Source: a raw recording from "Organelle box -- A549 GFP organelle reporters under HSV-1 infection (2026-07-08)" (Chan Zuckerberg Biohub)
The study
Live A549 human lung adenocarcinoma cells, each well carrying one GFP-tagged organelle marker, are left uninfected or given mCherry-tagged herpes simplex virus 1 (HSV-1) at MOI 3 and imaged on a spinning-disk confocal.

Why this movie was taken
It is one of 32 infected fields (wells B2, C2) with this marker, beside 18 uninfected fields (A2, D2); nobody chose it for what it shows, and it may be uneventful. Top left: GFP-tagged TOMM20 (mitochondrial outer membrane), a maximum projection that may not span the cells' whole depth. Top right: label-free phase, one plane, reconstructed from brightfield. Bottom left: the virus's mCherry, which fills infected cells, one plane. Bottom right: Hoechst (DNA), one plane. Seven frames, at 0, 3, 6, 9, 12, 15 and 18 h after virus was added; 0.351 µm per pixel. Cells can move, divide or detach unseen between frames. Fluorescence is shown at gamma 0.7 with fixed contrast, and the brightest parts can saturate; bleaching, drift and focus are uncorrected. Fields of one well may overlap and are not independent replicates.

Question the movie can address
Do the mitochondrial marker, cell shape, viral mCherry and nuclear DNA stain change over 18 h after virus is added, and if so when and in which cells?

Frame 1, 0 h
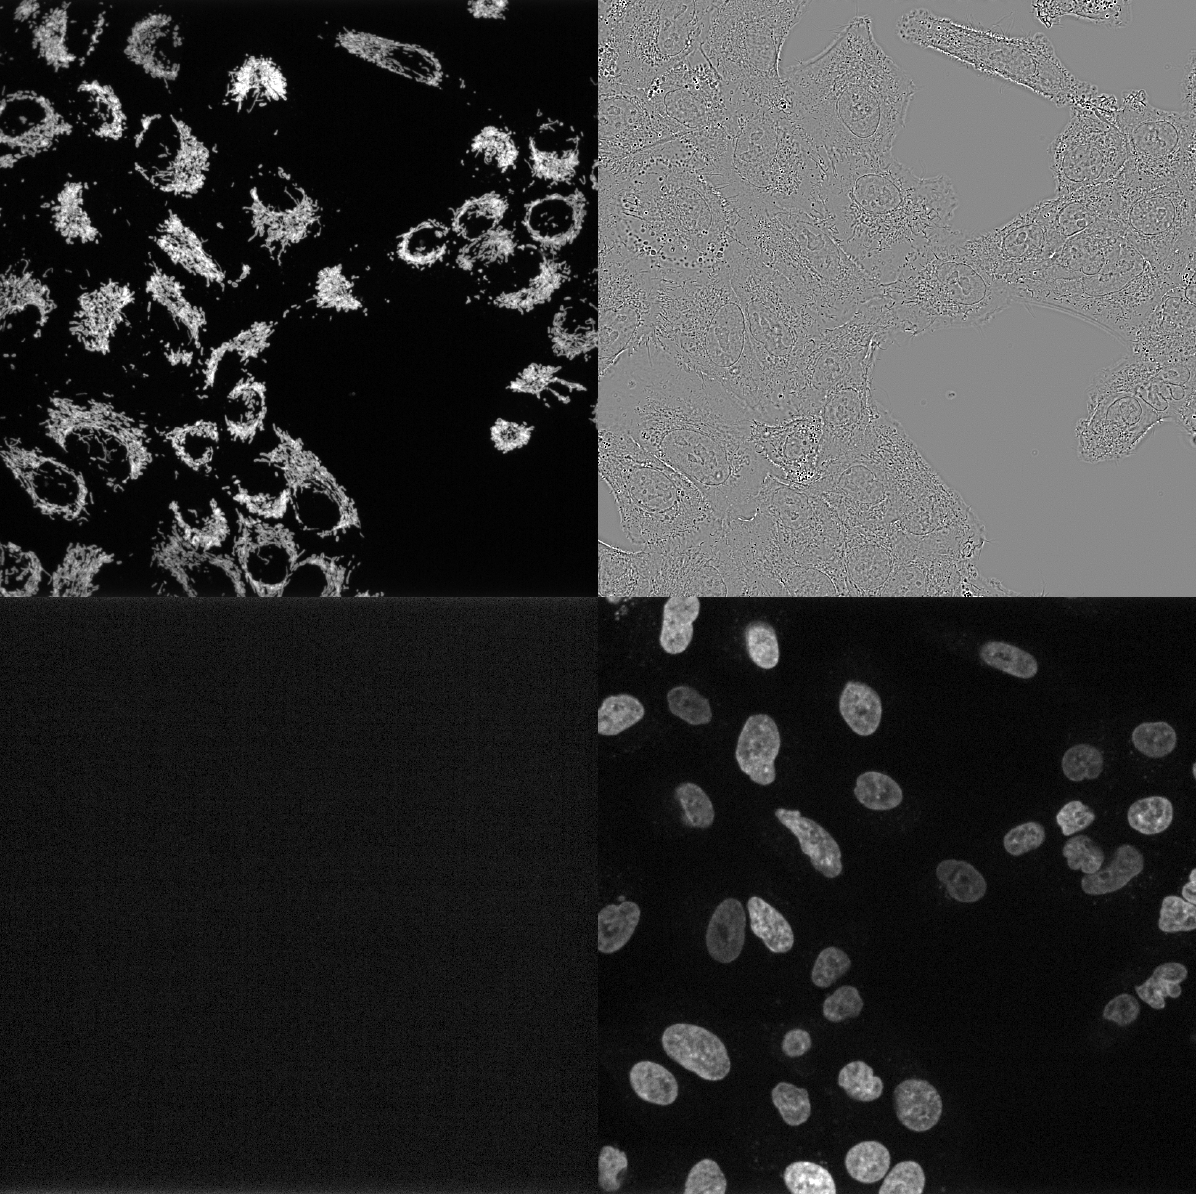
These A549 cells are an adherent lung epithelial line whose mitochondria normally form a dynamic network, with fusion, fission and transport along microtubules setting its shape and position. TOMM20, part of the import receptor of the outer membrane, outlines that network. The experiment adds HSV-1, which in other work delivers its genome to the nucleus, transcribes and replicates it there, and redirects the host cell within hours. At MOI 3 most cells would be expected to receive virus, although effective infection may be lower.

At 0 h the cells look healthy and uninfected. They lie flat and spread in a patchy sheet with thin margins bordering cell-free areas. Their mitochondria are short rods and tubules packed around the nucleus, encircling it in some cells and massed on one side in others, with a few scattered toward the periphery; this asymmetry is therefore a baseline feature, not a viral effect. The nuclei are mostly smooth ovals with textured chromatin and darker patches, probably nucleoli, though several are lobed or indented before any infection could act. No cell shows mCherry above background, as expected before viral gene expression, so the frame cannot tell which cells have bound or taken up virus.

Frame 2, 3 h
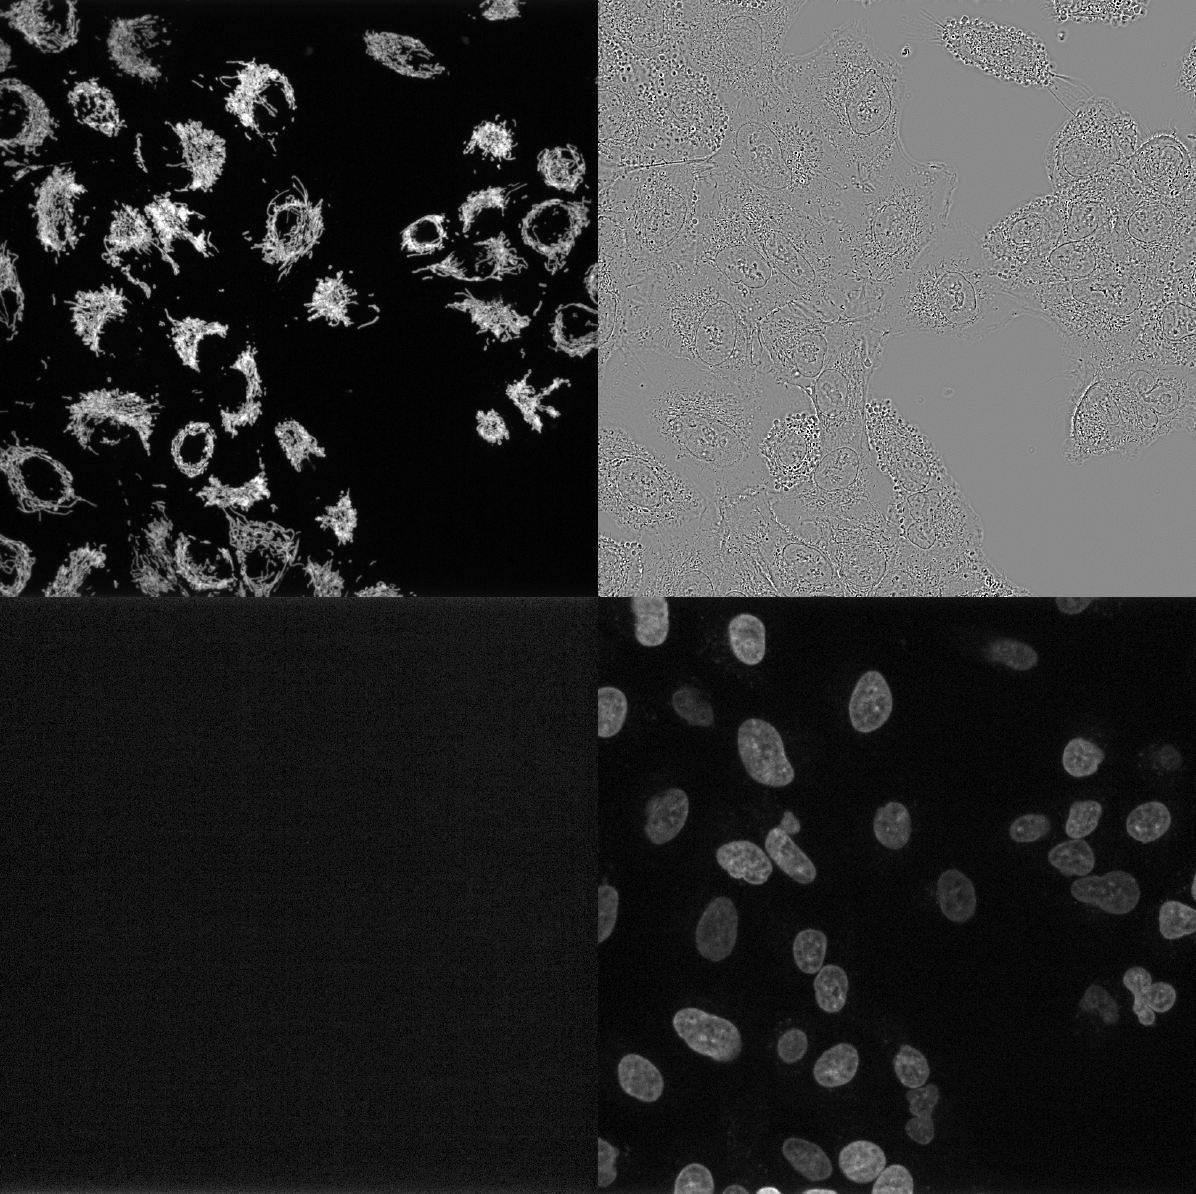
Mitochondria have begun to elongate and join up in many cells: the short rods seen at 0 h have given way to longer, curved tubules, clearest in the cell beside the central gap and in those along the lower part of the sheet. Fusion has probably outpaced fission. Free mitochondrial ends per unit length have fallen by about an eighth, a drop also present in two other infected fields but in neither of two uninfected fields, so recovery from handling alone is an unlikely cause. In other work HSV-1 lengthens mitochondria from 4 h (PMC11045090). The networks remain perinuclear, either ringed or one-sided.

No cell yet shows mCherry above background. This does not exclude infection, because in other work HSV-1 genes are already being transcribed by 3 h, while a fluorescent protein must still accumulate and mature.

The cells are still motile and rearranging. The elongated cell at the upper edge has shortened into a thicker, granular oval, leaving thin retraction fibres to its neighbour. At the lower free margin, two smaller cells now occupy the place of one large cell, possibly after an unseen division. Nuclei show no consistent change in shape or chromatin texture.

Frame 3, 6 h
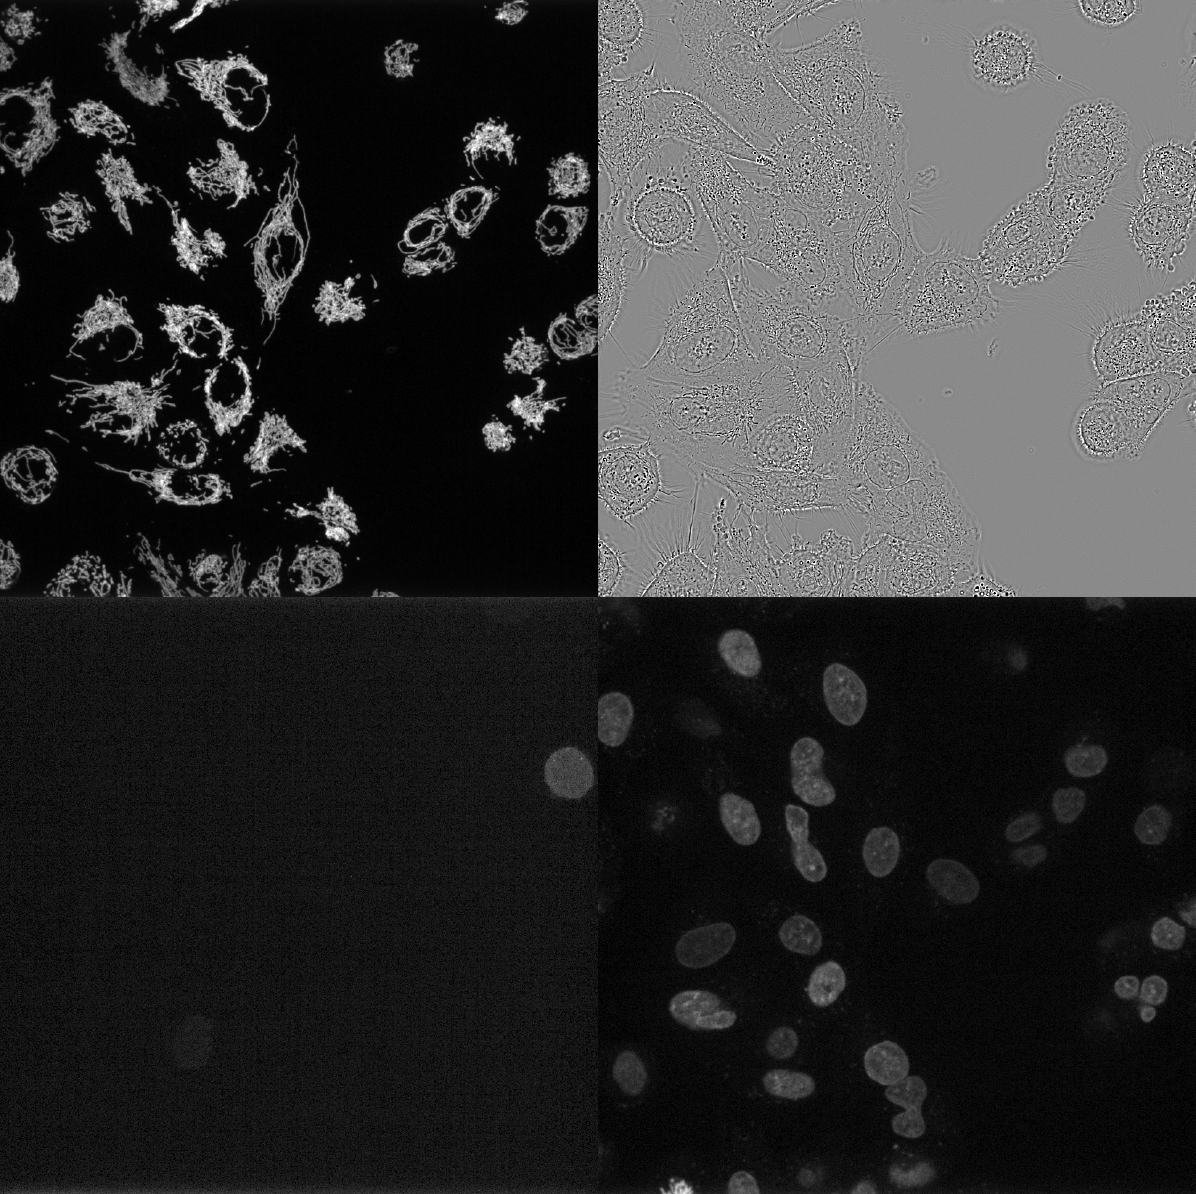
Viral gene expression has become detectable, with mCherry rising above background between 3 and 6 h in three cells. The brightest, at the right margin, is rounded and was already compact at 3 h. Two much fainter ones lie within the lower sheet and at the top edge. The other cells may be uninfected or still below detection, since uptake and expression vary from cell to cell.

In the faint lower-sheet cell, the continuous perinuclear mitochondrial ring has broken into sparse, short pieces, probably by fission, while most neighbours have lengthened their tubules further. Infection could drive this, but one cell cannot establish it. A cell at the lower edge also has punctate mitochondria without visible mCherry; its bright, clumped DNA suggests mitosis or death instead.

Many mCherry-negative cells have also changed shape. The upper cell has rounded up, several others have retracted leaving fine fibres, and the cell beside the central gap has stretched into a spindle with its mitochondria aligned lengthwise, probably along microtubules. Uninfected fields keep spreading and filling their gaps over the same hours, so this retraction goes with virus addition and may be early infection not yet reported by mCherry. Nuclei have also dimmed in Hoechst, by about 40% since 3 h, far more than uninfected ones; stain loss, chromatin change or altered cell height could each contribute.

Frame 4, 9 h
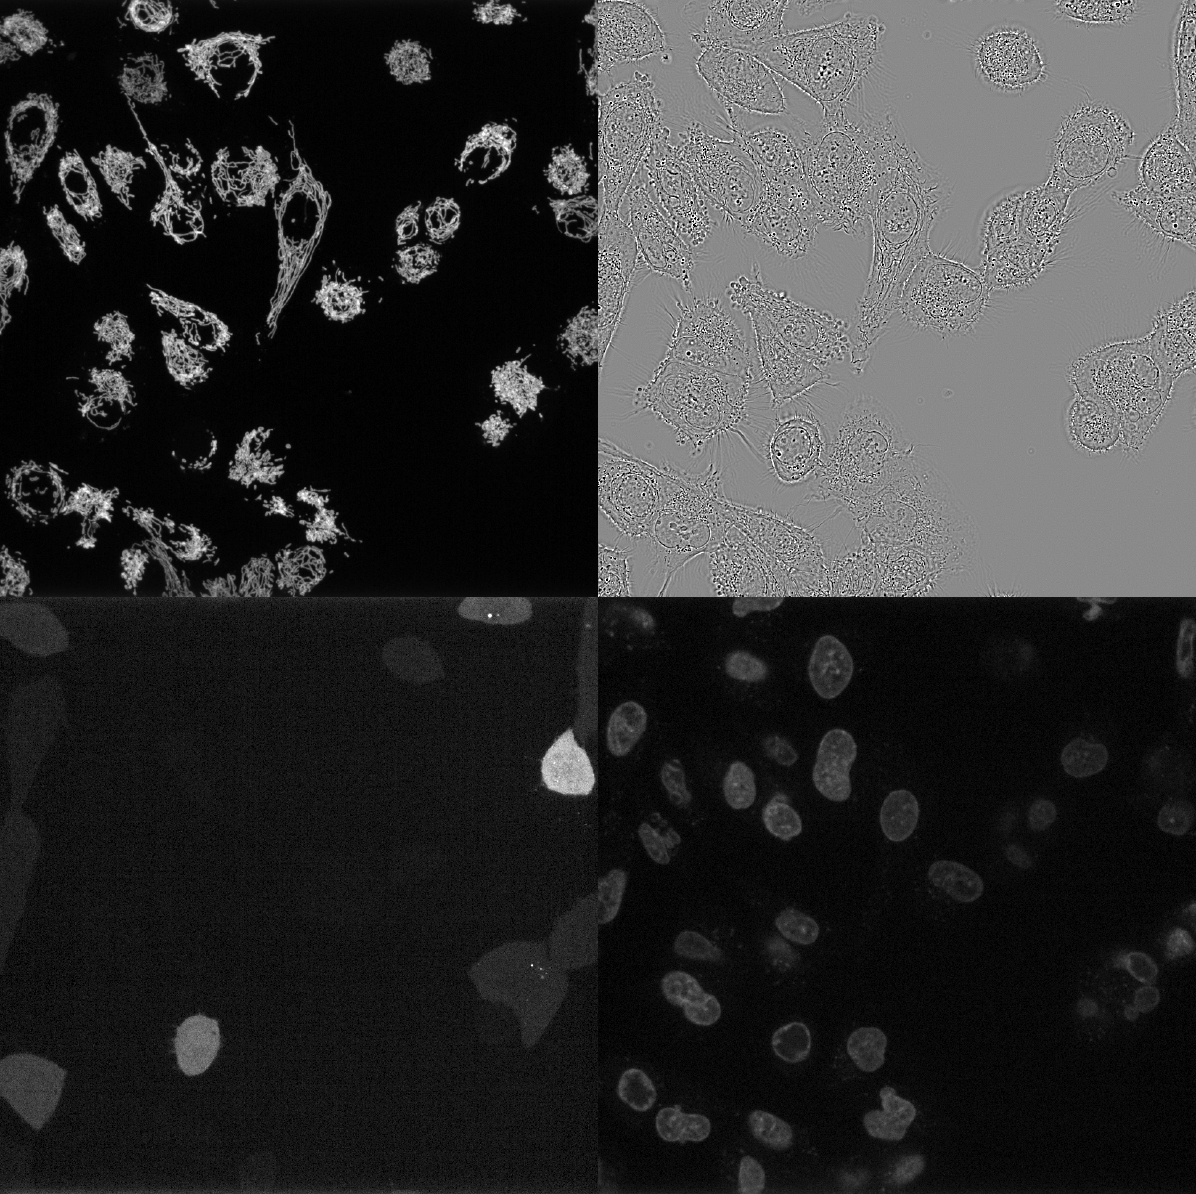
Viral gene expression has spread to many more cells and strengthened in the first three. About eleven others now show clear mCherry, including the upper cell that rounded by 6 h, so early infection may have contributed to that rounding. A few more, among them the compact cell of the central chain, are only at the edge of detection. The staggered onset probably reflects differences in viral dose and host state.

The infected lower-sheet cell has advanced furthest: it has rounded up, its mitochondria show only as a sparse arc of fragments, and its DNA stain now forms a rim around a darker interior. Nuclei of the mCherry-positive cells at lower left and in the lower-right cluster show similar rims. In other work, growing HSV-1 replication compartments push host chromatin outward (PMC6832731), which probably explains this, though no marker here shows those compartments.

Two cells of the lower-right cluster, divided by a sharp border at 6 h, now share one outline, even mCherry, a single mitochondrial mass and several nuclei. They have probably fused; in other work HSV-1's envelope glycoproteins gB, gD and gH/gL suffice to fuse cells (PMC10892784).

The brightest cell keeps a dense, compact mitochondrial network and the mCherry-negative spindle long tubules. Mostly mCherry-negative cells have also pulled apart, opening gaps that uninfected fields close, so retraction does not wait for visible mCherry.

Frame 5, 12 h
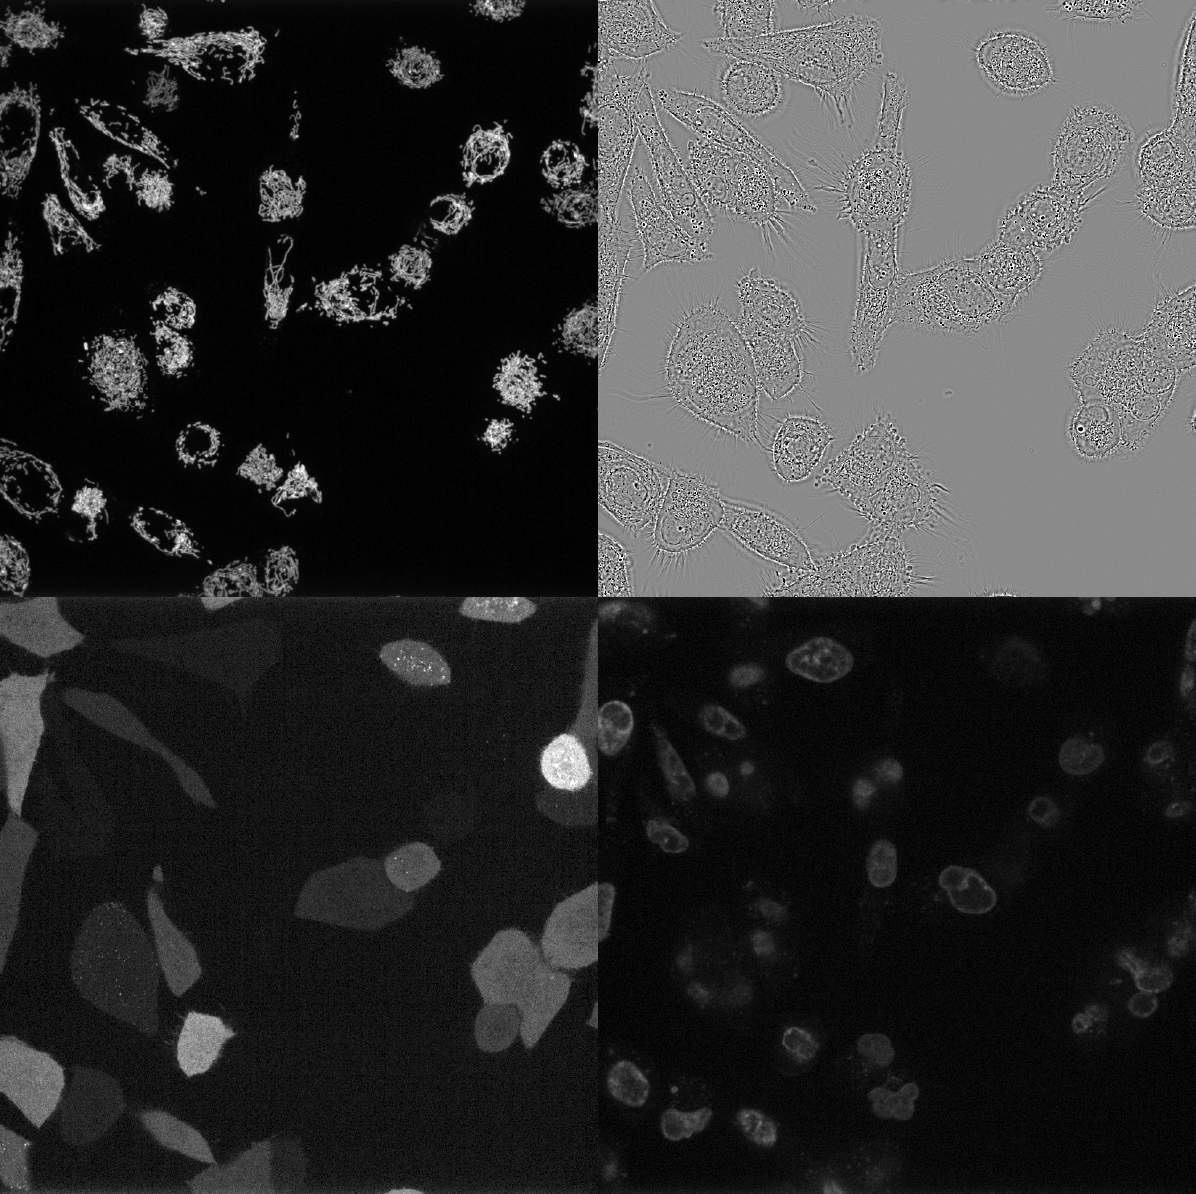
Viral gene expression has now spread to most of the field: about 25 cells show mCherry, and nearly all those positive at 9 h are brighter. Later onsets could reflect slow first infections or spread from neighbours, which these frames cannot separate.

At lower left, two mCherry-negative cells that met at a clear border at 9 h have become one large cell with a single outline, one mitochondrial mass and uniform weak mCherry dotted with fine specks. This is probably a second fusion.

One cell in the central chain shows the sequence well. Compact and barely detectable in mCherry at 9 h, it is now clearly positive and more spread, with loosened, mostly short mitochondria and DNA pushed to a rim around dark interior zones, consistent with growing viral replication compartments. The brightest cell, earlier an exception, has rounded further and its dense mitochondria have opened into a ring, so it may simply have lagged.

The lower-sheet cell now has a fuller ring of fragments, so its sparse arc at 9 h probably reflected position or focus more than mitochondrial loss. Dense networks persist in the lower-right cluster and upper cell despite stronger mCherry; remodelling still varies. Beside the central gap, a neighbour with its own tangled network now lies across the spindle cell, whose ends still show tubules on either side, without visible mCherry.

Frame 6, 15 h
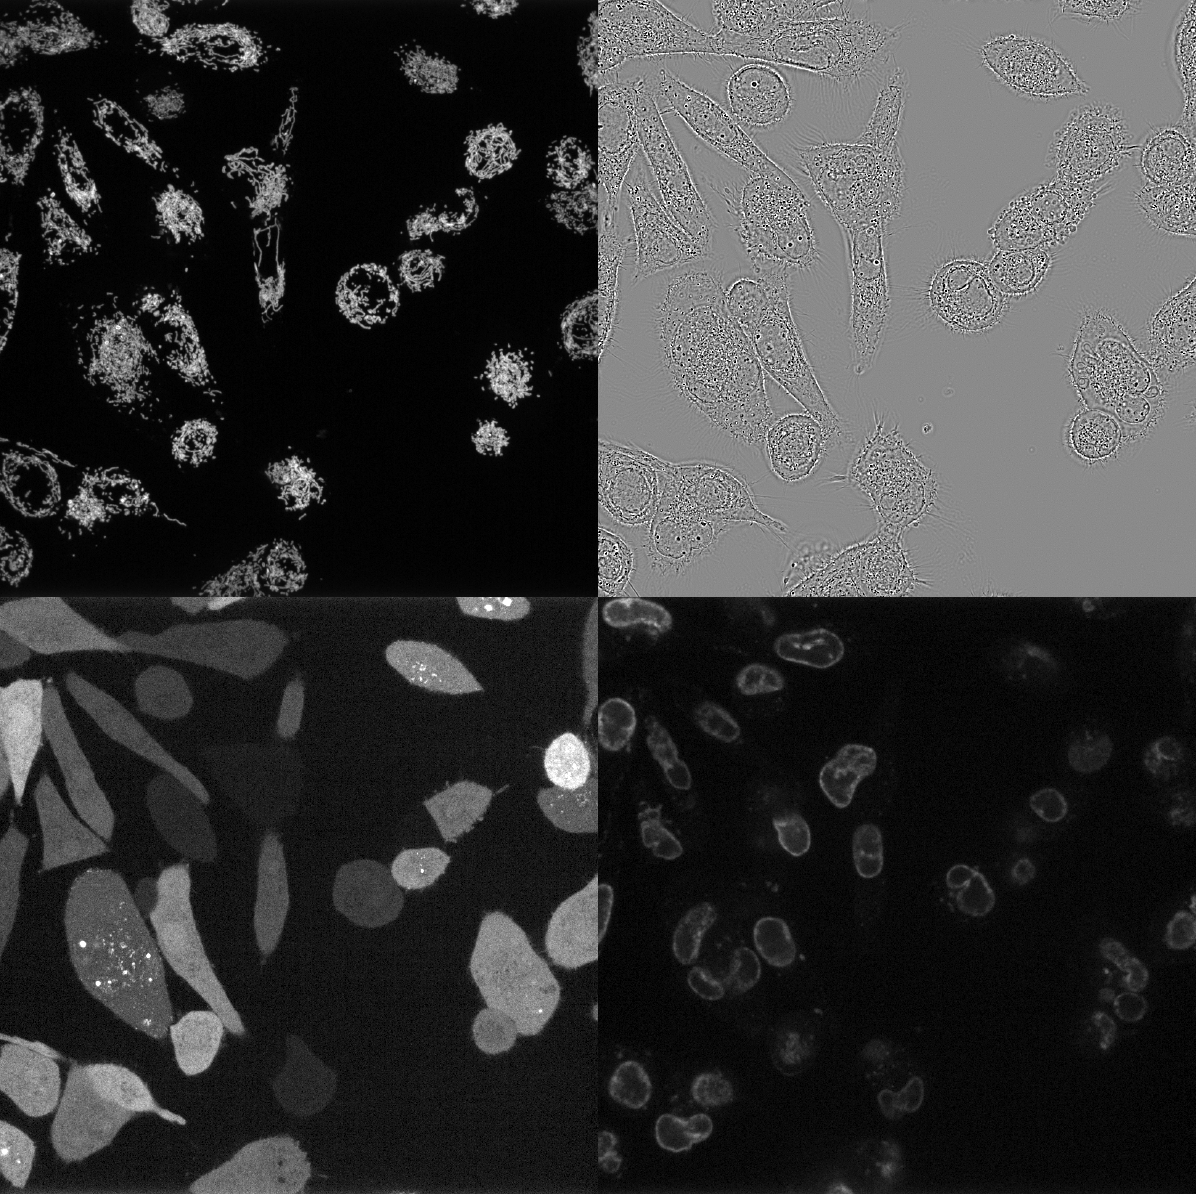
Viral gene expression now reaches almost every visible cell, and most earlier positives are brighter. The cells flanking the central gap have joined late. Two mCherry-positive ends of similar brightness lie either side of a very faint cell, so one spindle cell probably passes beneath that neighbour. Its lower end keeps long parallel tubules, so infection need not dismantle them promptly.

The very faint neighbour already has a strong DNA rim, so nuclear remodelling is not tied to mCherry level. Rims are now widespread, although some nuclei have simply come into focus.

Cell shape diverges: the central-chain cell has rounded up with its mitochondria in a ring, while the cell beside the large lower-left cell has elongated, its mitochondria now short and scattered.

Fusion probably continues. The adjoining mCherry-negative pair at the lower free margin now has one outline, one mitochondrial mass and even, weak mCherry. The large lower-left cell shows three rimmed nuclei, supporting its origin from more than one cell.

In that large cell, fine mCherry specks have become larger, brighter bodies, and similar ones occur in the upper oval cell. They may be lysosomes, where mCherry stays fluorescent despite acid (PMC3931630), or protein aggregates.

